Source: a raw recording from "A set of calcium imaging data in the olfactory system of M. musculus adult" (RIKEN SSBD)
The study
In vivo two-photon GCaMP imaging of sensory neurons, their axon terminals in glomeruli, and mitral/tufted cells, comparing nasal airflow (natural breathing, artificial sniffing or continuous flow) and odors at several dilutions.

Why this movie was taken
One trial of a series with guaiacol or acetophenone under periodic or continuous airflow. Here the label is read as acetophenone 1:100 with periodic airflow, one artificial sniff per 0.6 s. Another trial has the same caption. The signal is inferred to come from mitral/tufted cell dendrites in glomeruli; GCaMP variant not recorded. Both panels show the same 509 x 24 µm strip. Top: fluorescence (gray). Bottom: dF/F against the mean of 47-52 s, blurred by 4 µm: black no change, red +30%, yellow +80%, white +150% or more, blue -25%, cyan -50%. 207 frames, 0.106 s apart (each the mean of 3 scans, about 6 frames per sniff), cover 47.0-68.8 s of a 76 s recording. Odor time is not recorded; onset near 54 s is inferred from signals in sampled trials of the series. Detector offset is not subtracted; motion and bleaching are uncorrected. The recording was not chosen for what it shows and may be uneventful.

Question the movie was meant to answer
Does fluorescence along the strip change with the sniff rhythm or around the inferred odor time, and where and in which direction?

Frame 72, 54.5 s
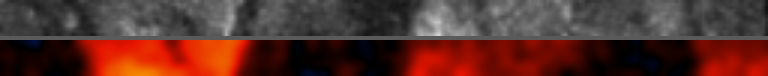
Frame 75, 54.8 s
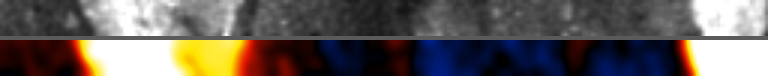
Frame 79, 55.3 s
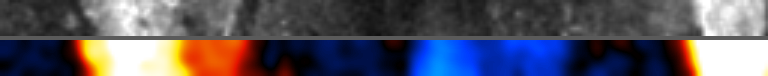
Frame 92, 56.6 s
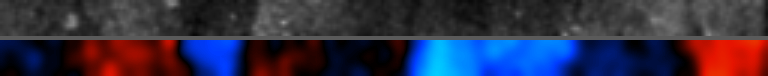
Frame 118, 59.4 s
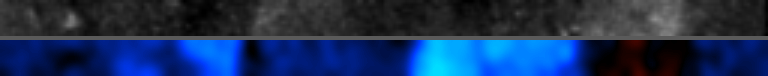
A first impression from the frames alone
Weakly modulated tissue peaks earlier in each sniff during the probable odor period, then returns abruptly. Frames: between-tissue peaks near 55.4, 56.1, 56.7, 59.7 and 60.4 s come about 0.15 s earlier in the sniff than before odor; near 60.5-61 s the timing moves back toward the earlier phase. Established: odor identity can be carried by response timing within the sniff. Inference: weak odor input or a change in local inhibition may retime activity with little change in mean, so amplitude maps would miss it. The shift also gives an internal hint of odor offset.

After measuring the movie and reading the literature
Weakly responding tissue peaks earlier during strong odor
While a strong odor was probably present, three weakly responding stretches of tissue peaked about 0.12-0.2 s earlier in each artificial sniff in both of two trials, and in neither of two trials of a different, weaker odor; without an airflow record or blank trial the cause is not settled.

What is missing comes first: there is no airflow trace, blank trial, sensory-axon recording or second animal. The timing change is well measured; its cause is not tested.

Without odor, activity in this strip follows artificial sniffs at 0.599 s. A bright pair pulses strongly; weaker tissue pulses about 0.28-0.42 s later. Continuous-flow movies show no clear rhythm before odor, so it is linked to airflow.

At about 54.5 s acetophenone drives three zones hard; these and the pair then go dark to the end of the movie. The between-tissue and far-left tissue keep pulsing but peak more than 0.10 s earlier in 8 of 8 odor sniffs, against 0 of 11 before and 0 of 12 after, in both acetophenone trials. Two guaiacol trials give 0 of 9 and 0 of 8 (fits overlap between sniffs). Between-tissue moves from 0.276 to 0.138 and back to 0.258 s. A wrong clock within 0.597-0.601 s cannot remove this.

Several results complicate the reading. The phase drifts later by about 0.1 s during odor. The left tissue stays slightly early afterwards, and the right stretch stays about 0.1 s early in most sniffs, so 'returns abruptly' holds for between and mostly for left tissue only. Driven zones in guaiacol also advance slightly. The change is not timing alone: between-tissue modulation doubles and means fall about 10%. The late half of the cycle drops from odor start, while early bins exceed baseline only later.

Cutting off late-sniff activity by inhibition, with slower early excitation, fits these bins but is inferred. Loss of inhibition from the silenced pair is unlikely, as the pair remains dark after timing has largely recovered. A moved air pulse is disfavoured by guaiacol trials and by the pair's residual phase, but not excluded. Shared stray light is also not excluded: subtracting two gap signals keeps the between-tissue advance, whereas doubling a third, next to driven tissue, abolishes it. Averaging over three scans blurs all periods equally and would not create a trial-specific shift.

Odor-evoked phase advance is known: the nearest paper opened, PMC7378796, reports 269 to 207 ms in putative mitral cells during excitation. The probable source paper is titled for phase coding of odor identity but could not be opened. What remains possibly new is an advance with lower mean in weakly driven tissue. It was seen in two trials, three stretches and one field, with odor, dilution and delivery line confounded, so the finding is real but largely ordinary.

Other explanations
1. Shared stray light or diffuse neuropil signal with early phase, about 15-20% as main cause. For: all three stretches and some dark zones carry an early component in odor; subtracting 2x the right-hand gap (x 690-694) removes the advance (between +0.04 and +0.01 s; left +0.04 and +0.23 s), and in main 3x the left gap (x 84-89) removes it in left tissue (-0.01 s). Against: that right gap borders strongly driven tissue and carries its own phase change, so it may over-subtract (inference); subtraction of 1-3x the gap at x 244-248, also bordering driven tissue, keeps the between-tissue advance at 0.12-0.18 s in both trials, and 1-3x the left gap keeps 0.07-0.19 s. Between-tissue modulation (about 0.02-0.05) far exceeds that of silenced zones (0.003-0.01).
2. Airflow pulse itself earlier, about 10-15%. For: three stretches advance together; no flow trace or blank. Against: guaiacol trials keep timing in these stretches; the small residual pair modulation stays at +0.03 s and lobe B moves only 0.11 to 0.06 s; shifts are unequal. Odor and possibly delivery line differ between trials, so not excluded.
3. Direct weak odor excitation alone, about 20%: does not explain the early loss of late activity and lower mean.
4. Disinhibition because pair and lobes fall silent, about 5%: they remain dark after timing has largely returned.
5. Noise, aliasing, motion or clock error, under 3%.

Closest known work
Nearest opened: PMC7378796. Putative mitral cells in anesthetized mice advance spikes during excitatory odor responses, 268.6 to 206.7 ms after inhalation; putative tufted cells do not; it credits the general effect to Fukunaga 2012 and Igarashi 2012. Same: odor advances sniff timing. Differs: single-cell spikes, natural sniffing, 62 ms, increased firing; here population fluorescence, fixed artificial sniff, 120-200 ms, mean down about 10%. Left as possibly new: only the lower-mean, larger-modulation advance in weakly driven tissue.
Iwata et al. 2017 (no PMC id, not opened): odor phase coding, probable source.
PMC3610170 (opened by search terms): respiration-coupled mitral/tufted activity probably airflow-driven; no matching shift in passages read.
PMC13116878 (opened by search terms): only the citation of Iwata 2017 seen.
PMC3260228 (abstract only): odor carried by spike timing without rate change. PMC3027679 (abstract only): flow rate reshapes bulbar odor response.
PMC6325545 and PMC12236928 (opened by search terms): no match.

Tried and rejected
Pair contamination as cause of the baseline phase (pair stays dark after odor while timing returns). Pure-trough account (early bin gains later). 'Little change in mean' and 'amplitude maps would miss it' (mean down about 10%, between-tissue modulation doubled). Clock error (0.597-0.601 s cannot remove the shift). Pair as live clock in acetophenone (nearly silent). Left-blob motion in odor (too noisy). Gap subtraction as a decisive stray-light test: result depends on the gap chosen.
Could display processing produce it? The strip is averaged over y and over three scans (0.106 s, about 5.7 samples per sniff); this blurs timing equally before, during and after odor, and cannot create a shift in two trials and not in two others. Spatial smoothing may mix neighbours at borders, but interior bins agree. The display cut at 47-68.8 s hides earlier and later activity, so full recovery is not seen. Gamma was inverted; dF/F colors were not used for phase.

